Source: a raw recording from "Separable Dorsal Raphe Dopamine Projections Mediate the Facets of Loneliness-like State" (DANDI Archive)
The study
The authors ask how dorsal raphe dopamine input and 24 h of social isolation affect the way central amygdala neurons represent social and non-social stimuli. DAT-Cre mice express the red-light-gated channel ChrimsonR, or tdTomato as a control, in dorsal raphe dopamine neurons.

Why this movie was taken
It is one of many sessions (group-housed with or without red light, or isolated) and was not chosen for what it shows. Male C401 (ChrimsonR, subordinate rank, P133) was group-housed, in a session with red light on dopamine axons in the amygdala. It moves freely in a three-chamber arena: 5 min exploring, then 10 min with an unfamiliar juvenile mouse and a new object under cups. The clip starts 6.7 min into 16 min, by protocol in the second phase. Approach and light-pulse times are not given. One-photon miniature microscope through a GRIN lens; neurons express GCaMP7f (brighter when active). Left: spatially filtered fluorescence. Right: each pixel minus its 25th percentile in the clip. An outer ring is the lens rim and can flicker with motion; the filter makes dark halos round active cells. The authors motion-corrected the movie; bleaching is uncorrected. Six raw frames averaged per frame, 0.3 s apart, 0 to 59.7 s; scale not recorded.

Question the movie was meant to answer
Which central amygdala neurons, if any, change activity during this part of the session, when, and where in the field?

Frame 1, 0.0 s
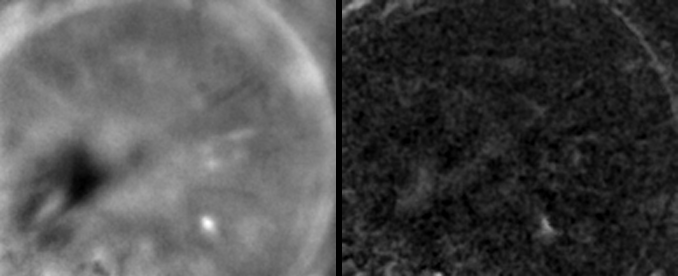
The central amygdala is a mostly GABAergic nucleus whose neurons inhibit one another and project to brainstem and hypothalamic targets, so a few active cells can shape the output by silencing others. Dopamine neurons of the dorsal raphe send axons here. From other work, their dopamine acts through D1- and D2-type receptors, slowly tuning excitability, and many of these neurons can co-release glutamate, which acts faster. Red light on the ChrimsonR axons should drive that release while the mouse can visit a juvenile or an object. GCaMP7f reports the resulting spiking indirectly, as calcium entering each neuron during firing.

At the start the imaged population is largely quiet. One compact, soma-sized source stands out brightly, but only a sliver along its edge exceeds its own low baseline. It is therefore probably a neuron with steadily high calcium or strong expression, slightly displaced by brain motion, rather than one in a large transient. A few fainter sources between it and the lens rim are near baseline, and the close-up tissue beside the rim shows no clear active soma. The dark, branching structure across the field is probably a blood vessel absorbing light. Nothing here reveals whether light is on or whom the mouse is near.

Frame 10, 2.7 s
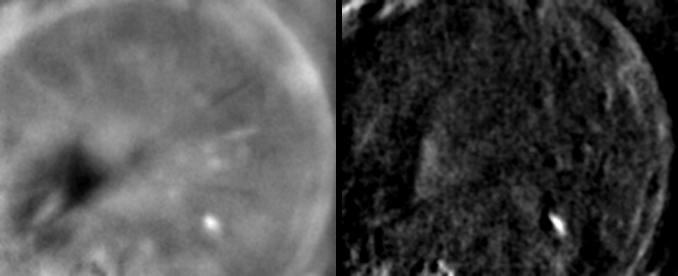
The central amygdala population stays largely quiet, and the main event is movement of the tissue under the lens rather than firing. At about 0.9 s the lens rim, the vessel borders and fine linear structures all rise above baseline together, too abruptly and along too many non-cellular edges for a shared calcium response. The mouse probably moved its head, shifting the brain slightly in a way that rigid motion correction would not fully remove.

The bright neuron supports this: it keeps about the same brightness and size but sits slightly displaced, so its signal above baseline is a sharpening sliver on one flank with a dark gap on the other. A small rise in its calcium could be hidden in that shift. The patch beside the large dark vessel is diffuse and follows its border, suggesting vessel displacement or changed blood absorption. Two small neighbours flicker near 1.2 s without lasting. No dopamine-driven response can be identified.

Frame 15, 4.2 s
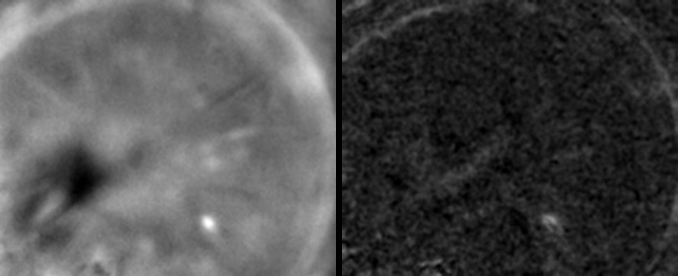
The tissue settles back toward its usual position under the lens, and the central amygdala neurons show no clear new firing. The displacement signal strengthens briefly at 3.0 s, then collapses between 3.6 and 4.2 s. The rim, the tissue beside it and the vessel-border patch all fade together, which fits the brain moving back after a head or body movement better than many neurons ending calcium transients at once.

This return gives a cleaner view of the bright neuron. Its soma stays bright, but its sharp one-sided sliver becomes a faint patch over the cell body. It therefore sits only slightly above its own low baseline, supporting steadily high fluorescence over a large transient; a small calcium rise or residual shift could explain the remainder. Its faint neighbours show no sustained rise. A weak band along the vessel branch remains, probably from altered blood absorption or slight misalignment. Any dopamine effect on excitability remains unseen.

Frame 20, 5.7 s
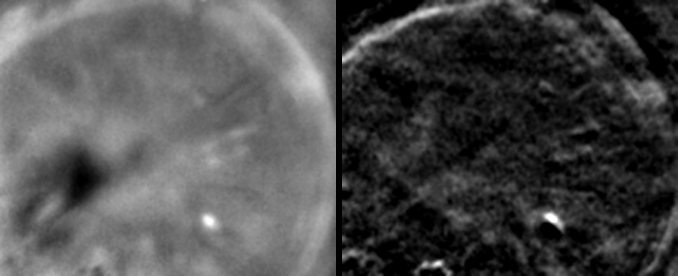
The brain tissue is rocking again under the lens, and the central amygdala neurons still show no firing that can be separated from it. The displacement signal returns at 4.5 to 4.8 s, nearly vanishes at 5.1 s and is strongest at 5.7 s, with the rim, the tissue beside it and the bright neuron rising and falling together. Repeated head movements, such as during walking or sniffing, would probably do this; dopamine's slow tuning of excitability would not be expected to reverse across the whole field within 0.3 s.

The bright neuron again has a bright flank beside a dark one, and its faint neighbours gain similar paired edges at 5.7 s, so they moved rather than fired. Near 5.1 s, when displacement is small, a thin tail appears beside the bright soma. It could be a proximal dendrite briefly in focus or filling with calcium, but it does not last, so I would not count it as activity.

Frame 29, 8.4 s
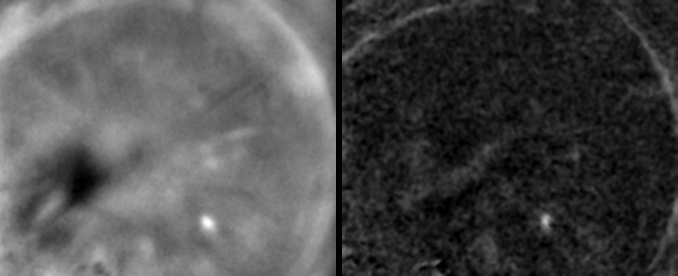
The brain settles again, more slowly this time, and the central amygdala neurons show no clear firing as it does. The displacement signal is still strong at 6.0 s, weaker by 6.6 s, holds at a partial level until 7.8 s, and is mostly gone by 8.4 s. A gradual fall could resemble calcium clearing after firing, but the lens rim and the tissue beside it fade with the cells, so the mouse probably held a slightly different head posture before the brain moved back.

The bright neuron follows the same course: its one-sided sliver shrinks to a small, weak patch over the soma, as at 4.2 s. That repeat supports steadily high fluorescence with at most a small calcium rise. A faint neighbour and a diffuse patch near it barely exceed the noise.

The band along the vessel branch outlasts most of the displacement, which favours altered blood absorption over misalignment, though a focus shift remains possible.

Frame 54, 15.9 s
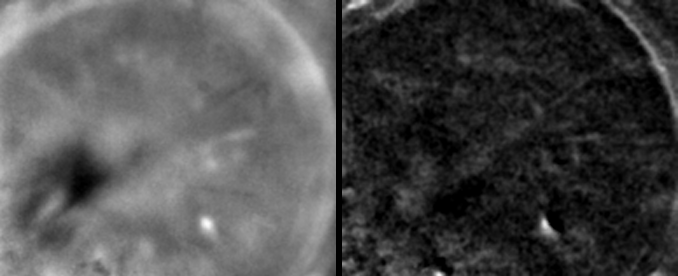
Two central amygdala neurons probably fire here, the first candidates that motion does not easily explain. A soft-edged, soma-sized patch near the field's lower edge, between the bright neuron and the large vessel, is barely above noise at 8.4 s, is strong from 9.0 to 10.2 s, and is still clear at 10.8 s. It then fades over about three more seconds. It exceeds what the same tissue position gives at other times, and a rise of about a second with a slower fall suits calcium entering during a burst of spikes and then clearing. A focus shift remains possible.

At about 14.7 s a faint, round, soma-sized source appears well across the vessel from the bright neuron while displacement is low. It persists at 15.9 s as the tissue moves again, so a weak but sustained calcium rise is likely.

A small spot beside the bright neuron, toward the vessel branch, also brightens weakly near 10.5 and 13.8 s, but the bright neuron's shifting edge makes it uncertain. The bright neuron itself mostly reports motion: its paired bright and dark flanks return at 13.5 and 15.9 s. The two clearer rises are about five seconds apart, which suggests sparse firing rather than a shared response, and neither can be tied to dopamine release or a social approach.

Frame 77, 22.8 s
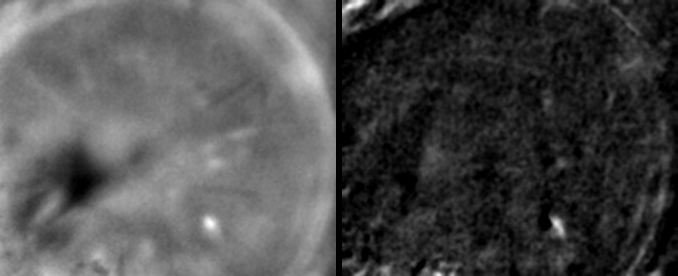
Two central amygdala neurons across the vessel from the bright cell probably fire while the brain swings beneath the lens. The clearer one is round and soma-sized: faint at 17.1 s, it rises sharply by 17.7 s and then fades through 19.2 and 20.4 s to a weak trace near 22 s. It far exceeds the signal at the same spot when the tissue sits in the same position at other times. A rise within about half a second and a decline over several seconds suits calcium entering during a burst of spikes, then clearing, perhaps with some continued firing. The neuron first seen at 14.7 s, deeper in that same territory, is still raised at 17.1 s and brightens again near 18.6 s before fading by 22.8 s. The two overlap in time but started about three seconds apart.

The large vessel looks darker at about 18 s, so a small change in focus may contribute, although it would not readily give the two cells different onsets.

The bright neuron shows the swing itself: its sliver sits on one flank until 18.3 s, becomes a dim patch over the soma at 20.4 s, and lies on the opposite flank by 22.8 s. A faint neighbour toward the vessel branch brightens with the same movement and gives no separate sign of firing. No population-wide response appears.

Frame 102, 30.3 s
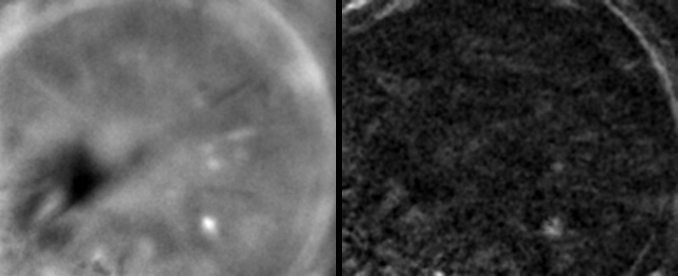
The central amygdala neurons show no firing that can be separated from movement here. The round neuron across the vessel that fired near 17.7 s keeps at most a weak trace at 23.7 s, as expected if its calcium has nearly cleared. Meanwhile the brain moves out of its 22.8 s position, briefly returns near it at 26.4 s, then settles into a different one from 27.9 s. The rim and vessel-border pattern at 26.4 s closely matches 22.8 s, so the mouse probably repeated a head posture.

The small neighbour between the bright neuron and the vessel branch is lost in the noise at 24.0 to 25.2 s and looks like a compact spot from 26.4 to 30.3 s. It is no brighter than it is at other times when the tissue occupies the same positions, so displacement of a steadily fluorescent cell explains it without a calcium rise.

The bright neuron's sliver becomes a dim patch over the soma, while its total brightness changes by only about 1%. That argues against a large transient there. Several quiet seconds after the earlier rises again fit sparse firing, though steady activity would be hidden in the subtracted baseline.

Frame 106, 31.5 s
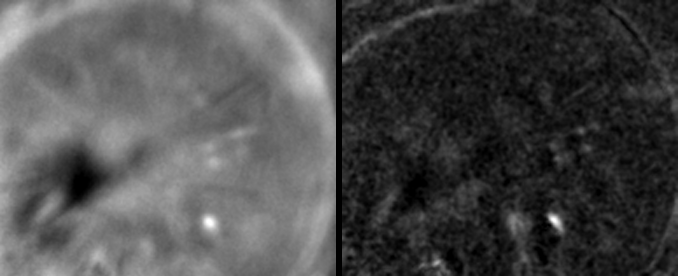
A central amygdala neuron between the bright neuron and the large vessel is probably starting to fire, one of the clearer candidates so far. Its soma-sized patch is absent at 30.3 s, faint at 30.6 s and near its peak by 31.2 to 31.5 s, when a weak tail extends toward the field's lower edge. A rise over about a second suits calcium building up during repeated spikes. The soft outline suggests a cell below focus, and the tail may be a dendrite or a second out-of-focus source.

Movement continues around it. The bright neuron regains its one-sided sliver and dark flank, and the rim pattern flips at 31.5 s, yet the new patch stays high through that flip and has no matching dark side, which favours calcium. From 30.6 to 31.2 s the large vessel also darkens while tissue along its borders brightens, so a shift in depth or in blood volume is happening at the same time and could help bring this cell into view. The specks near the vessel branch follow the movement. The response is local, and its link to dopamine or behaviour is unknown.

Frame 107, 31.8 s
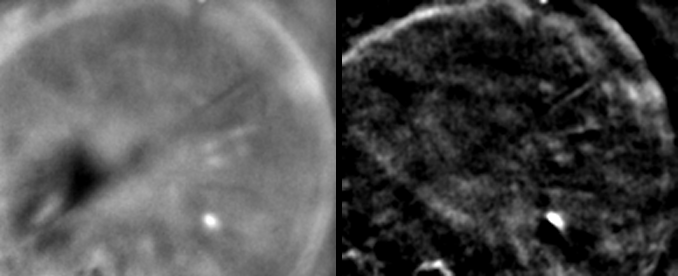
The brain lurches under the lens, the most abrupt shift of this stretch, and it covers most of what the central amygdala neurons are doing. Within 0.3 s the rim, the tissue beside it, the vessel border and the fine linear structures all rise above baseline, many with dark partners alongside. Unconnected structures changing together this fast fit a sudden head movement, not a shared calcium response or dopamine's slower tuning of excitability. The rim and the bright soma move in opposite directions, so the tissue really slides relative to the lens.

The bright neuron shows the same displacement, with a strong bright flank and a dark one beside it. Its soma brightens by only about 5%, as it does whenever the tissue sits here, so position or focus explains the change.

The neuron between the bright neuron and the large vessel is hard to pick out by eye from the diffuse tissue signal, but its signal has not collapsed: its place remains about as bright as at 31.5 s, above what this displaced position gives at another time. That fits calcium, which would not clear within 0.3 s, although such a large shift leaves the comparison less secure.

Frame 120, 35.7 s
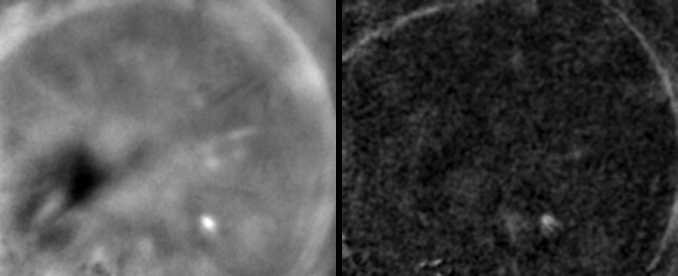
The brain holds the shifted position it reached at 31.8 s for about three seconds, eases slightly by 35.1 s, then returns abruptly by 35.7 s, so the mouse probably kept an altered head posture before moving again. The rim, the tissue beside it, the linear structures and the neighbours near the vessel branch fade together, too synchronously for calcium clearing independently from each cell.

The neuron between the bright cell and the large vessel follows its own slower course. Its signal declines through the held posture and is down to less than half of its 31.2 s peak by 35.7 s, when low displacement leaves a soft, soma-sized patch with a faint tail toward the field's lower edge. A decline over about four seconds that does not follow the rim suits calcium clearing while the cell fires less and less, although a focus change remains possible.

The bright neuron loses its dark flank and keeps a modest patch over its soma, while its total brightness returns to its usual level, so most of the change was displacement. Only a trace remains of its neighbour near the vessel branch, and no population-wide response appears.

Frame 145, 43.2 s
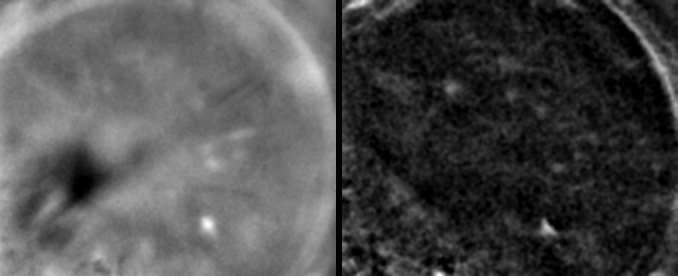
A central amygdala neuron across the vessel from the bright cell probably begins firing. Its round, soma-sized source is absent at 40.8 s, faint at 42.0 s and clear by 42.6 to 43.2 s. The lens rim and the tissue near the vessel show similar displacement at 40.8 and 43.2 s, yet the source is clear only at the later time, so calcium entry fits better than sideways motion, although a small focus change remains possible. It is a different cell from the one seen near 14.7 s, which lies about four soma widths away. At 43.2 s the round neuron that fired near 17.7 s also brightens weakly, about a second after this one, so it may be active again.

Meanwhile the neuron between the bright cell and the large vessel fades from 35.7 s to a trace by 40.8 s. That is compatible with calcium clearing as its firing slows, but the brain moves from 38.1 s, so the end of the decay is uncertain.

The bright neuron's patch over its soma at 36.9 s becomes an edge-weighted wedge, mainly displacement. The activity remains cell by cell, with no shared response to attribute to dopamine.

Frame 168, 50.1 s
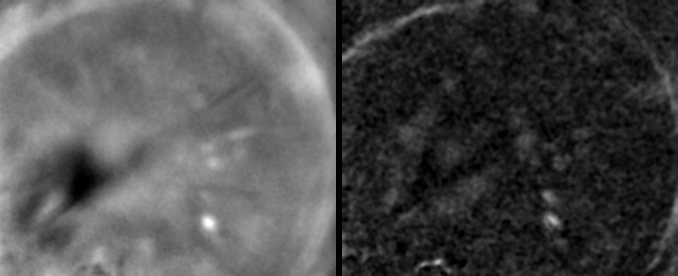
Several central amygdala sources brighten almost together, the nearest thing yet to a shared response. Between 45.3 and 46.2 s a round, soma-sized neuron appears across the vessel branch, near the fine dark line; a small spot rises beside the bright cell, toward the branch; a streak extends from beside the bright soma toward the lower edge; and a faint patch appears at the branch's end. They then part. The round neuron is gone by 48 s, the spot is nearly gone by 47.4 s, and the streak peaks near 46.8 s and is still weakly present at 50.1 s. Lateral displacement is small, and the separate decays suit calcium clearing cell by cell. The large vessel darkens at onset, however, so a depth shift could contribute.

A common fast input could align such onsets. In slices, dorsal raphe dopamine axons evoked fast glutamate currents in 17 of 21 central amygdala neurons (PMC4752823), but no light or approach time is available to test that here.

The bright soma does not brighten, so the streak could be its dendrite or another neuron; its long axis points away from the lens centre, as astigmatism can stretch off-axis cells. The 43.2 s neuron fades to about half its peak. At 49.8 to 50.1 s the spot and the patch at the branch's end rise again together.

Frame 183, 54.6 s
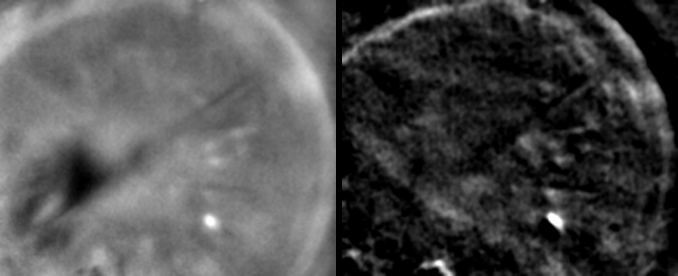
Two central amygdala sources on the bright cell's side of the vessel probably carry a sustained calcium rise together before movement takes over. The small neighbour beside the bright cell dims but does not vanish during the shift at 51.0 s, peaks at 52.2 to 52.8 s and is still strong at 54.0 s. A soma-sized patch where the vessel branch fades out follows a similar course, peaking at 52.2 s. Both exceed what the same tissue positions give at other times, and both persist while the rim pattern changes, so firing fits better than displacement. Their shared timing suggests a common input, or a focus change that favours both.

Part of the large vessel darkens from 51.6 to 54.0 s while a patch beside it brightens, most at 52.8 s. Altered blood absorption or a depth shift could do this, though an out-of-focus cell in the patch is possible. The bright neuron is only about 3 to 5% brighter, and its peak reaches the top of the display range, so a small calcium rise there cannot be excluded.

By 54.6 s the rim, vessel borders and linear structures rise together, and the bright neuron regains a strong flank beside a dark one. The mouse probably moved its head abruptly, as at 31.8 s. Both sources remain raised at that moment, but nothing ties them to dopamine.

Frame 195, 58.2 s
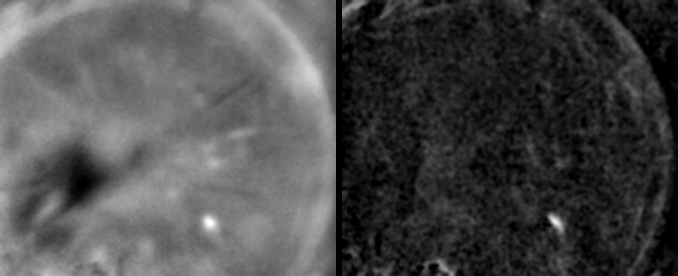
The brain holds a shifted position for about three seconds with small rocking, then settles, and while it does so two central amygdala sources finish their calcium rise; no clear new firing appears. The rim, linear structures and cells near the vessel branch weaken at 55.2 and 56.4 s, strengthen again at 55.8 and 57.0 s, then fade together by 58.2 s. Calcium in separate neurons would not be expected to follow the lens rim so closely, so the mouse probably kept an altered head posture, as after 31.8 s. The diffuse tissue signal near the large vessel mostly follows the same course and contains no distinct soma.

Beneath that rocking, the small neighbour of the bright cell and the source at the end of the vessel branch fall steadily from 54.6 s. Both are near baseline by 57 s, although displacement is again strong then. A decline that ignores the rim's reversals suits calcium clearing rather than tissue moving back.

The bright neuron's sliver shrinks at 58.2 s to a slanted patch over the soma. It brightened by up to about 12% in the held posture, only a little more than this position gives at another time, so position or focus explains most of the change.

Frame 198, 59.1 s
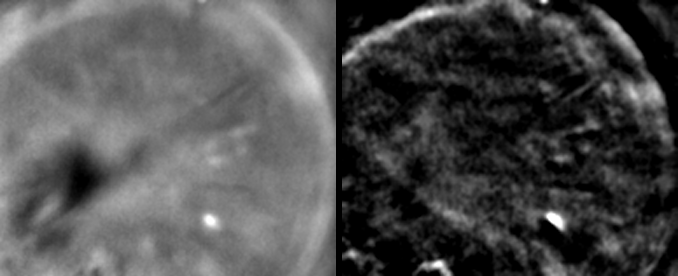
The brain comes almost to rest and then moves again, and the central amygdala neurons show no firing that clearly separates from the movement. At 58.5 s displacement is very low, and apart from a small patch over the bright neuron, no soma stands clearly above its baseline. That argues against a large, shared calcium rise at that moment, although steady activity present through most of the clip would be subtracted with the baseline, including any slow dopamine effect on excitability.

From 58.8 to 59.1 s the lens rim, linear structures and cells near the vessel branch brighten together, many beside dark partners. The bright neuron shifts slightly and regains its one-sided sliver, so the mouse probably moved its head again. The diffuse band along the large vessel follows the same course and suggests vessel displacement, though one patch on its far flank is slightly stronger than this displacement gave at 55 to 57 s.

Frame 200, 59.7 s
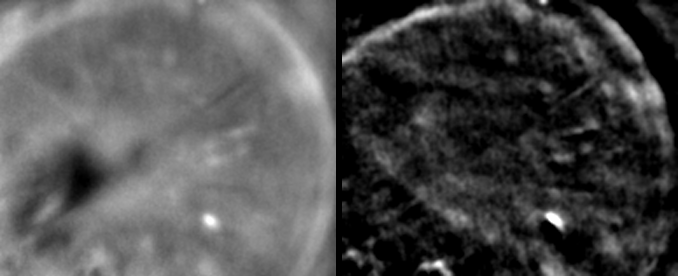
A central amygdala neuron across the vessel branch from the bright cell, well inside the rim, is probably beginning to fire. Its round, soma-sized source is absent at 59.1 s, faint at 59.4 s and clearer at 59.7 s, while the rim and the bright neuron's paired flanks stay nearly unchanged. A rise over about half a second without a dark partner suits calcium entering during spikes, though the clip ends before its decay could confirm this, and a small focus change remains possible. It lies about four soma widths from the 17.7 s neuron and about eight from the 43.2 s neuron, so it is another cell.

On the large vessel's far flank, a softer patch brightens at 59.4 s and remains at 59.7 s, beyond what a similar displacement gave at 55 to 57 s. It could be a second, out-of-focus cell, but it is diffuse and lies in the band that moves with the vessel, so my confidence is low.

The clip ends with small, local candidates, some grouped within a second as near 45.6 and 52 s, but with no population-wide response and nothing that can be tied to dopamine or to social contact.

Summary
Central amygdala neurons are mostly GABAergic and inhibit one another, so a few active cells could shape the nucleus's output. From other work, dorsal raphe dopamine tunes their excitability slowly, while glutamate from the same axons evoked fast currents in 17 of 21 of these neurons in slices (PMC4752823). Here activity was sparse: about ten small, local calcium rises, most lasting one to several seconds. A soft-edged cell near the lower edge rose at 8.4 to 9.6 s, and two round cells across the vessel at 14.7 and 17.7 s. A cell between the bright cell and large vessel rose at 30.6 to 31.2 s and faded by about 40 s, and another cell across the vessel rose at 42.0 to 43.2 s. At 45.3 to 46.2 s several sources rose nearly together, and at 49.8 to 54 s two rose as a pair. A further cell appeared at 59.4 s. The brightest neuron changed mainly with displacement. Brain shifts, probably from head movements, dominated the rest, most abruptly at 31.8, 54.6 and 59.1 s.

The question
Partly. The firmest candidates stand above what the same tissue position gives at other times and then decline: the round cell across the vessel at 17.7 s, the cell between the bright cell and large vessel at 31.2 s, the cell across the vessel at 43.2 s, the group at 45.6 to 46.8 s (a round cell across the vessel branch, a small neighbour of the bright cell, and a streak toward the lower edge), and the neighbour with a source at the branch's end at 52.2 s. The 9.6 and 14.7 s cells are weaker, and the 59.7 s source lacks a decay. A focus shift is not excluded for any of them. I saw no population-wide response, and baseline subtraction hides steady activity. Without light or approach times, no change can be linked to dopamine, juvenile or object.

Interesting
1. One neuron stays bright throughout without a clear large transient, and a bright cell sits at the same place relative to the vessel in this mouse's isolated, light-off session. It could fire tonically, express more GCaMP7f or be unhealthy. I am sure of the brightness, not its cause, and its peak often reaches the top of the display, which could hide small rises. Unfiltered traces over the whole session, slice recording and histology would separate these.

2. A streak beside that neuron brightened at 45.6 to 46.8 s and faded over several seconds while the soma did not brighten. It could be a dendrite with local calcium. It could equally be a separate cell: its long axis points away from the lens centre, GRIN lenses have strong off-axis astigmatism (PMC10838304), and the isolated session shows a similar streak well away from the bright cell. My confidence in either is low. Two-photon imaging with a static red label would test this.

3. Part of the large vessel darkened near 18, 31, 46 and 52 to 54 s, close to times when neurons rose. Blood volume and firing may both change with arousal or locomotion, or a shift in depth may sharpen the vessel and bring cells into view; the cells' separate decays argue against depth alone. Confidence is low to moderate. Imaging a plasma dye alongside a calcium-independent fluorophore, with head motion recorded, would help.

